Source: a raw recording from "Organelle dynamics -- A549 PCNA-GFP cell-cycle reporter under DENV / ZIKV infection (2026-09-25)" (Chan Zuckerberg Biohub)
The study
A549 human lung adenocarcinoma cells, endogenously tagged with PCNA-GFP, were left uninfected (well C2) or infected at MOI 5 with dengue virus (C3) or Zika virus (C4), with 33 fields filmed per condition. Cells were seeded at 70,000 per well and imaged live in 3D on a combined label-free and light-sheet microscope. The archive collects organelle and cell-cycle dynamics under infection.

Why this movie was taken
It is one dengue field (well C3) of many, not chosen for what it shows, and may be uneventful. Left panel: PCNA-GFP fluorescence (white), a reporter of S-phase DNA replication foci. Right panel: label-free phase of the same field, one plane. There are 91 frames, 30 min apart, from 3 h to 48 h after infection; virus was added before filming. Scale 0.227 µm per pixel. Fluorescence is a projection that may not span the cells' whole depth, shown at fixed contrast with gamma 0.55; the brightest parts can saturate. Bleaching, drift and focus are uncorrected. No channel reports which cells are infected. Fields of one well can overlap, so they are not independent replicates.

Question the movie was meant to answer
How do PCNA signal and pattern, cell division, and cell shape and survival behave over time in a dengue-exposed culture, and do they differ from uninfected or Zika-exposed wells?

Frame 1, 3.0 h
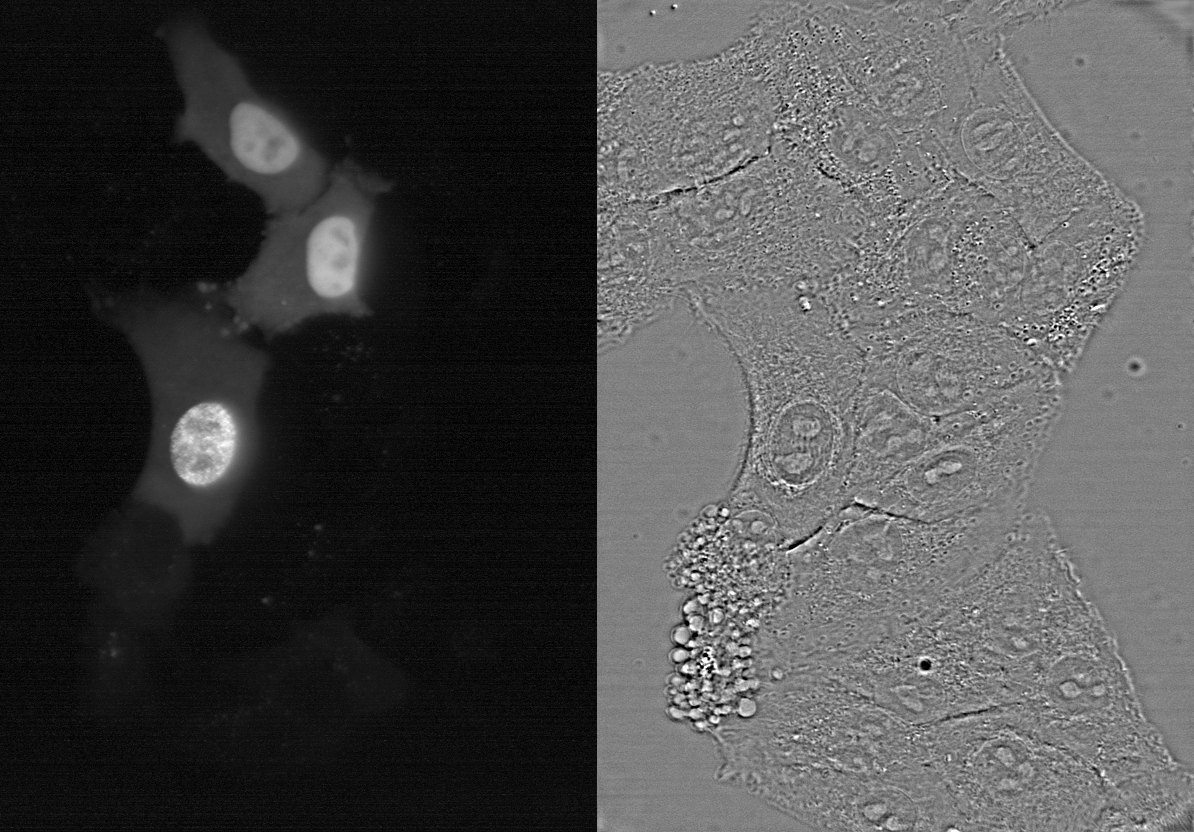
A549 cells form a flat epithelial island here, and PCNA-GFP gives a cell-cycle readout in the few that carry it. PCNA is the ring-shaped clamp that holds DNA polymerases on their template. Loaded at clusters of replication forks, it forms foci in S phase; in G1 and G2 it is mostly diffuse in the nucleoplasm. Dengue, an RNA virus, replicates on ER membranes in the cytoplasm without using the host's replication forks, so any effect on PCNA would probably be indirect, through stress, cell-cycle or death signalling.

At 3 h, three cells express the reporter strongly. The lowest is replicating DNA: fine, dense foci fill its nucleus, suggesting early S phase. The two above it have smooth nuclear PCNA, excluded from nucleoli, so they are in G1 or G2, which one frame cannot separate. Most neighbours have intact nuclei with nucleoli in phase but little or no signal, probably because tagging is mosaic, so their cycle stage cannot be read.

The sheet is spread and cohesive, except for a mass of blebs and vesicles at its edge, probably a dying cell. In other dengue infections, virus-induced death takes many hours longer, so this one probably has another cause.

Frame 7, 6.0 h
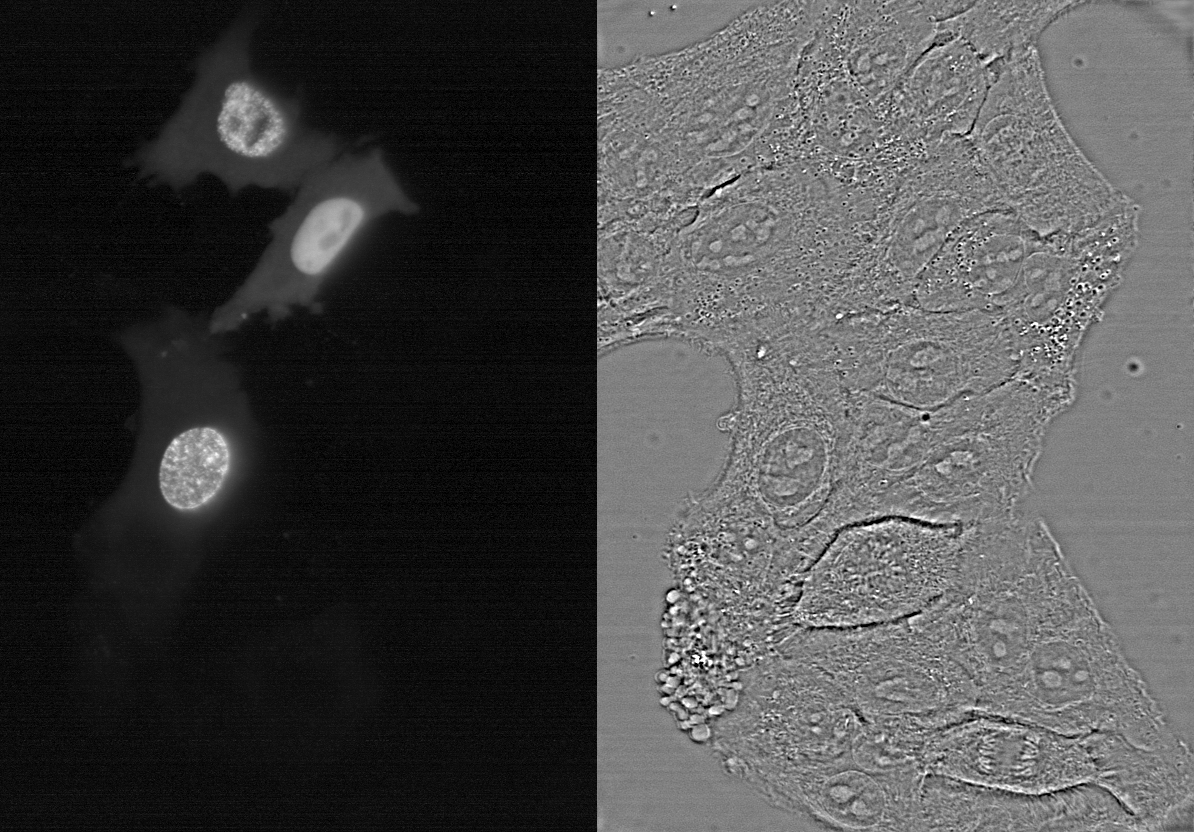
The upper reporter cell starts DNA replication in this interval. Its PCNA stays smooth through 4.5 h, then by 5.0 h is gathered into bright foci around dark nucleoli, as clamps are loaded at newly fired origins. That switch places it in G1 at 3 h, resolving the earlier ambiguity. The lowest cell moves deeper into S phase: its fine, crowded foci become more discrete and spread through the nucleus, probably as early-replicating euchromatin finishes and other domains take over. The middle cell stays diffuse, so G1 and G2 both remain possible.

Cells without readable PCNA are dividing too. One was rounded with an apparent chromosome plate at 4.0 h, and at 6.0 h a cell low in the sheet is in anaphase, its two chromosome sets separating. The cell above it has retracted its margins and lost a clear nuclear outline, probably entering mitosis.

So S-phase entry and division both continue 6 h after virus addition. The blebbed mass has shrunk, with no obvious new death nearby.

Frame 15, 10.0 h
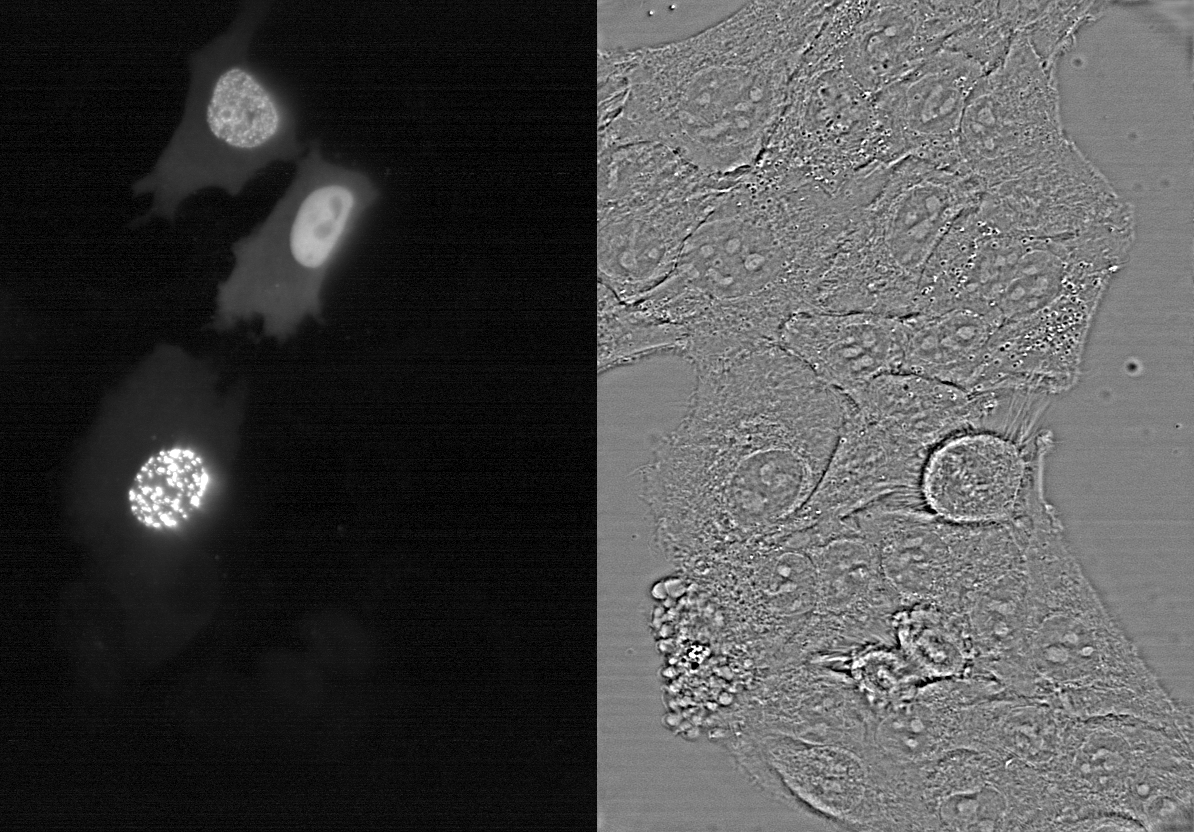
The lowest reporter cell progresses from mid to late S phase. Through about 8.5 h its PCNA foci are dense and line the nuclear rim, where heterochromatin often lies. They coarsen by 9.5 h and by 10 h form fewer, larger, very bright clusters, as expected when the last heterochromatin blocks replicate. The upper cell remains in S phase, its finer foci filling more of the nucleus. The middle cell has stayed diffuse for 7 h, long for a typical G2, so G1 or an arrest looks more likely.

Division continues: the retracted cell noted at 6 h had split into two round daughters by 6.5 h, another pair appeared at 7.5 h and flattened within an hour, and a cell is rounded now, probably in mitosis. Between 9.5 and 10 h, a spread cell lower in the sheet contracted into two small, rough, blebbing bodies. This could be a vigorously blebbing division or apoptotic collapse; respreading would tell. There is still no clear sign that dengue blocks the cell cycle.

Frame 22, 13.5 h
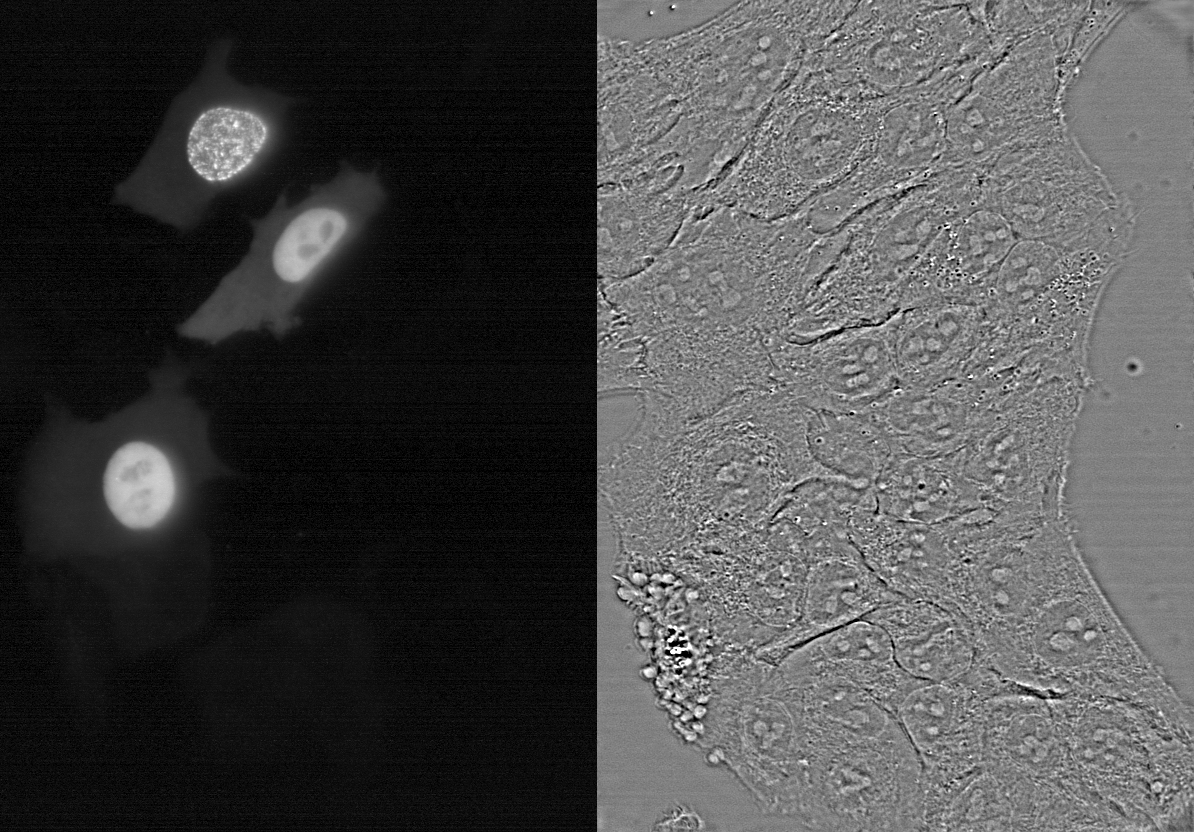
The lowest reporter cell finishes S phase and enters G2. Its large late-replication clusters give way between 10 and 10.5 h to smooth nuclear PCNA with a few bright spots. These fade over the next two hours, as the last forks probably terminate and clamps are unloaded into the nucleoplasm. Replication was already under way at 3 h, so its S phase lasted at least about 7.5 h. The upper cell advances to mid S: by 13 to 13.5 h its foci increasingly line the nuclear rim, about 8.5 h after S-phase entry. The middle cell is still diffuse after 10.5 h, so a long G1 or arrest remains likeliest.

The two blebbing bodies seen at 10 h lose their blebs and flatten by 10.5 h, which favours a vigorous division over apoptosis. The rounded cell also respreads, and another cell, rounded at the lower edge at 10.5 h with apparent condensed chromosomes, is flat by 11 h. Replication and division therefore continue, with no clear new death.

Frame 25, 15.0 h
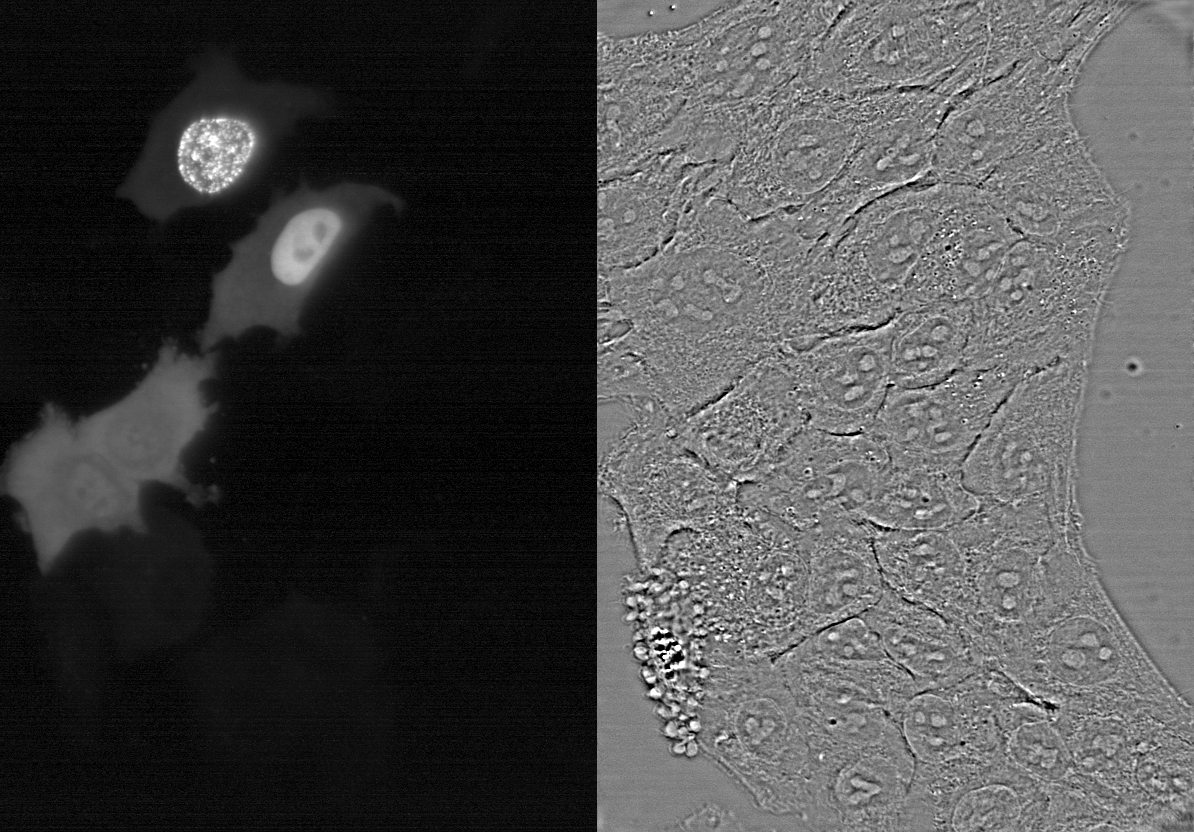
The lowest reporter cell leaves G2 and completes a division within an hour. By 14.0 h it has rounded on retraction fibres and its nuclear envelope has broken down. PCNA has spilled evenly through the cell, except for a faint dark band that is probably the metaphase plate. Two blebbing daughters have separated by 14.5 h and are spreading by 15 h. PCNA still fills their cytoplasm, with only faint nuclear outlines, so the re-forming nuclei have not yet concentrated it by import. Counting from the loss of its large replication clusters, G2 lasted roughly 3.5 h, with no sign of a prolonged G2 arrest.

The upper cell moves from mid toward late S: its foci coarsen at the rim and, by 15 h, gather into larger bright interior clusters, about 10 h after S-phase entry. The middle cell remains diffuse after 12 h. If the dividing cell is infected, which cannot be read here, dengue has not stopped it finishing its cycle.

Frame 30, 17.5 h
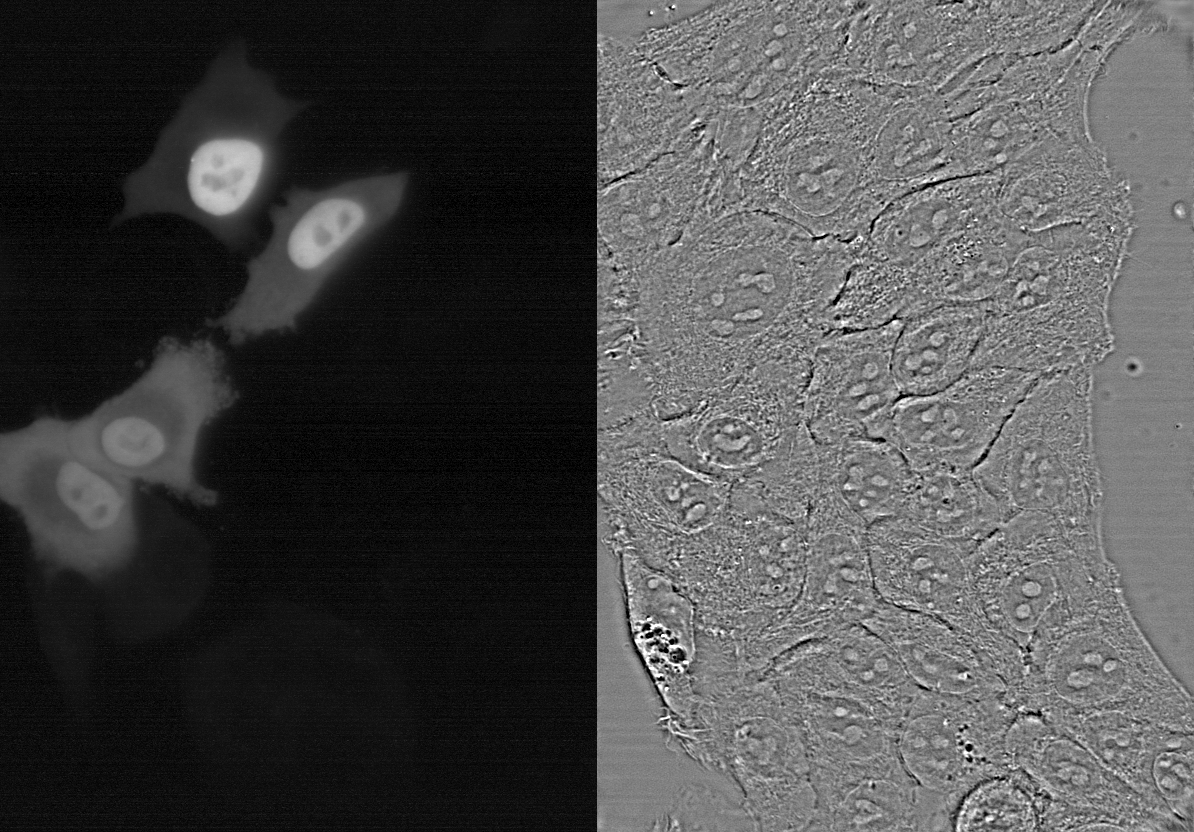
The upper reporter cell completes S phase and enters G2. Its PCNA gathers into a few large clusters by 16.0 h, as expected when the last heterochromatin replicates, then becomes mostly nucleoplasmic with scattered spots at 16.5 h and almost smooth by 17.0 h, with one faint spot left at the nuclear rim. Nearly all forks have probably terminated and released their clamps. Counting from S-phase entry near 5 h, replication took about 12 h, all of it after virus addition, with no sign of stalling.

The two daughters rebuild their nuclei: PCNA rises in the nuclei from 15.5 h as import resumes and shows no foci, consistent with early G1. The middle cell remains diffuse after 14.5 h.

The blebbed mass at the sheet edge loses its blebs between 16.0 and 16.5 h, leaving a spread cell with an apparent nucleus and the dark vesicles. My early reading of it as dying now looks doubtful: it probably recovered, although a neighbour could have engulfed the remains. Lower in the sheet, a cell rounds up by 17.5 h, perhaps entering mitosis.

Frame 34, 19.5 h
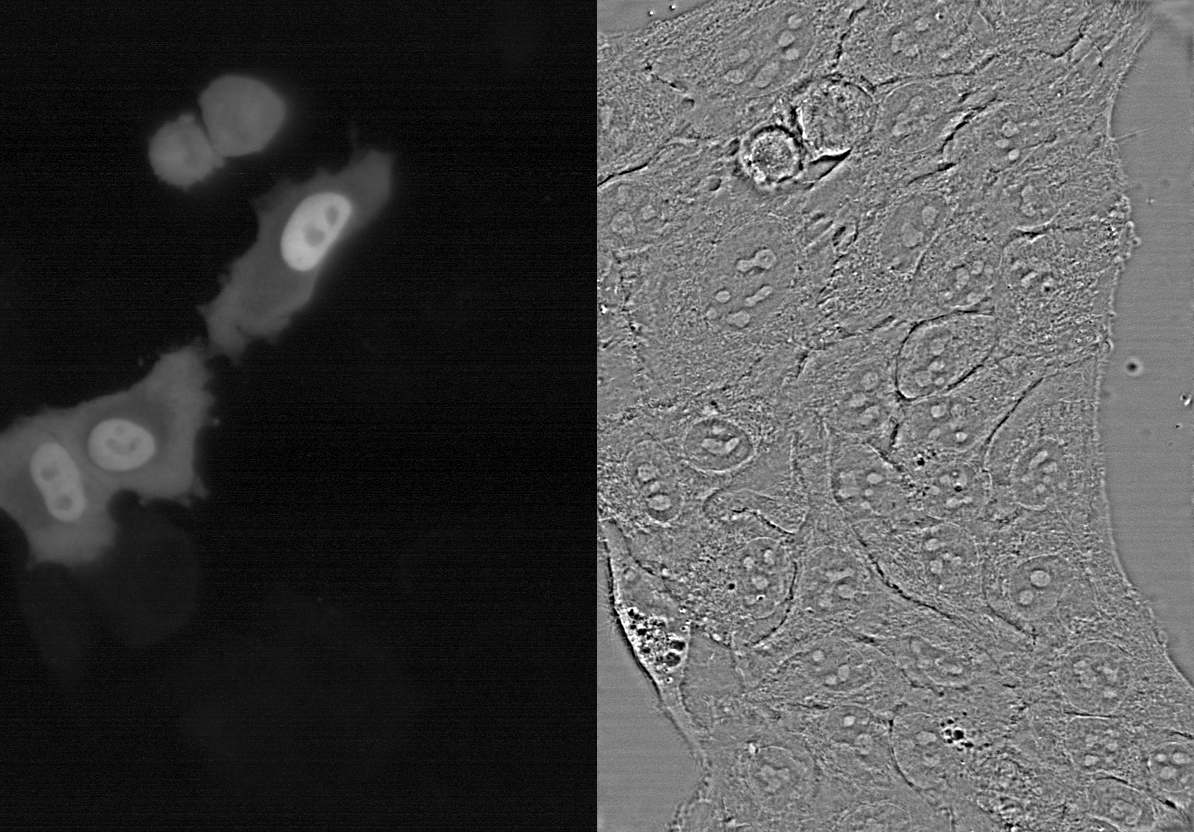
The upper reporter cell finishes its cycle by dividing. Its PCNA stays smooth and nuclear through 18.5 h. By 19.0 h the cell has rounded and PCNA fills it almost evenly, because the nuclear envelope has broken down. By 19.5 h it has cleaved into two touching daughters, with PCNA not yet concentrated in new nuclei. They look unequal in size, though tilt or differing depth could explain this. Counting from the loss of its large replication clusters, G2 lasted about 2.5 h, so there was no obvious G2 or mitotic delay. S-phase entry, replication and division all took place after virus addition, although its infection status is unknown.

The earlier two daughters keep diffuse nuclear PCNA five hours after division, consistent with G1; one has replaced its blebby margin with smoother, pointed edges. The middle cell remains diffuse after 16.5 h. The rounded cell low in the sheet is smaller at 18.0 h and flat by 18.5 h, which fits a completed division. No new death is apparent.

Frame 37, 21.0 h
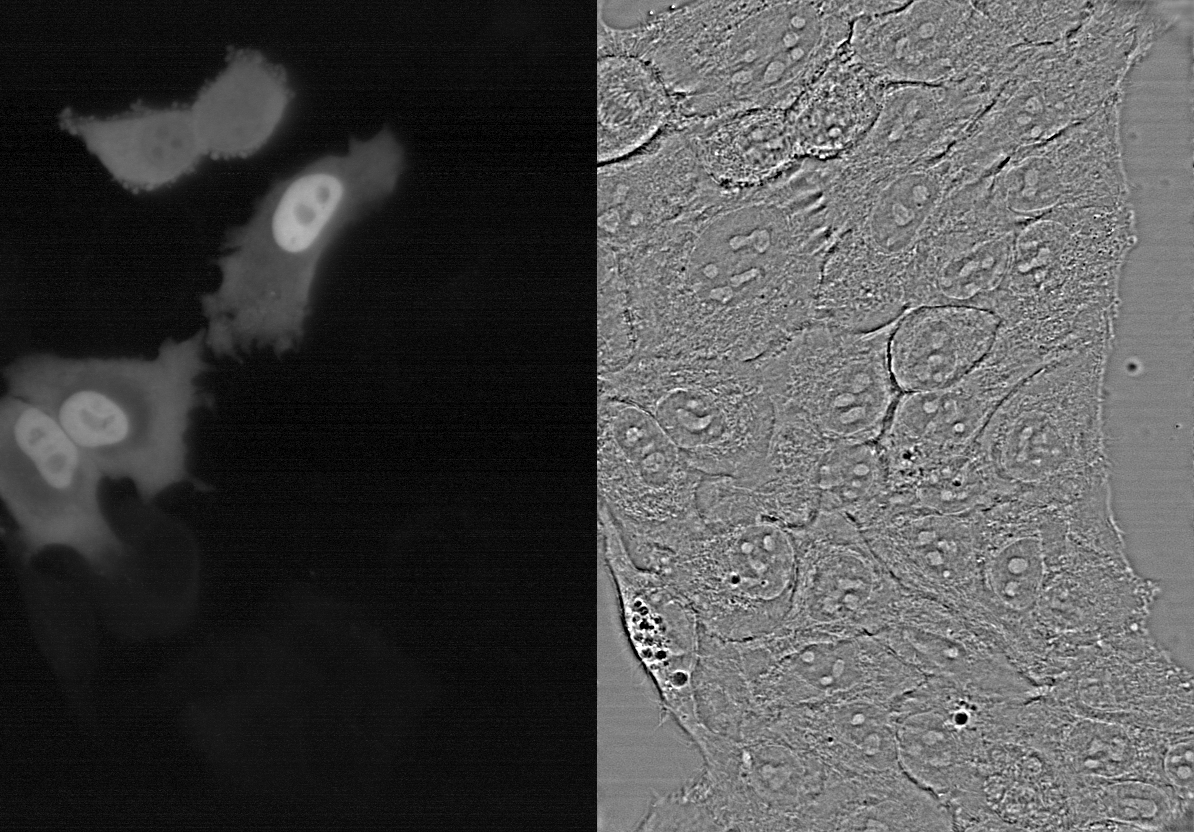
The upper cell's two daughters are completing mitotic exit: they flatten, still joined side by side, and extend blebby margins as cortical tension relaxes and adhesion resumes. Dark nucleoli appear within their nuclei from 20.5 h, so the nuclei are rebuilding. PCNA is still no higher there than in the cytoplasm 1.5 h after cleavage: in the more spread daughter the nuclear region is about 0.8 times as bright. The earlier daughters had begun to concentrate it within one to two hours. Import may be slower here, though the thick cytoplasm of these less spread cells would also lower the contrast.

Those earlier daughters keep smooth nuclear PCNA without foci 6.5 h after dividing, still consistent with G1. The middle cell remains diffuse after 18 h, which further favours a long G1 or arrest.

At the sheet's upper edge, opposite the free margin, an unlabelled cell has contracted and rounded by 21.0 h, perhaps entering mitosis. Low in the sheet, a cluster of small vesicles gives way to one larger body, probably by fusion. The vesicle-laden edge cell persists, and no new death is apparent.

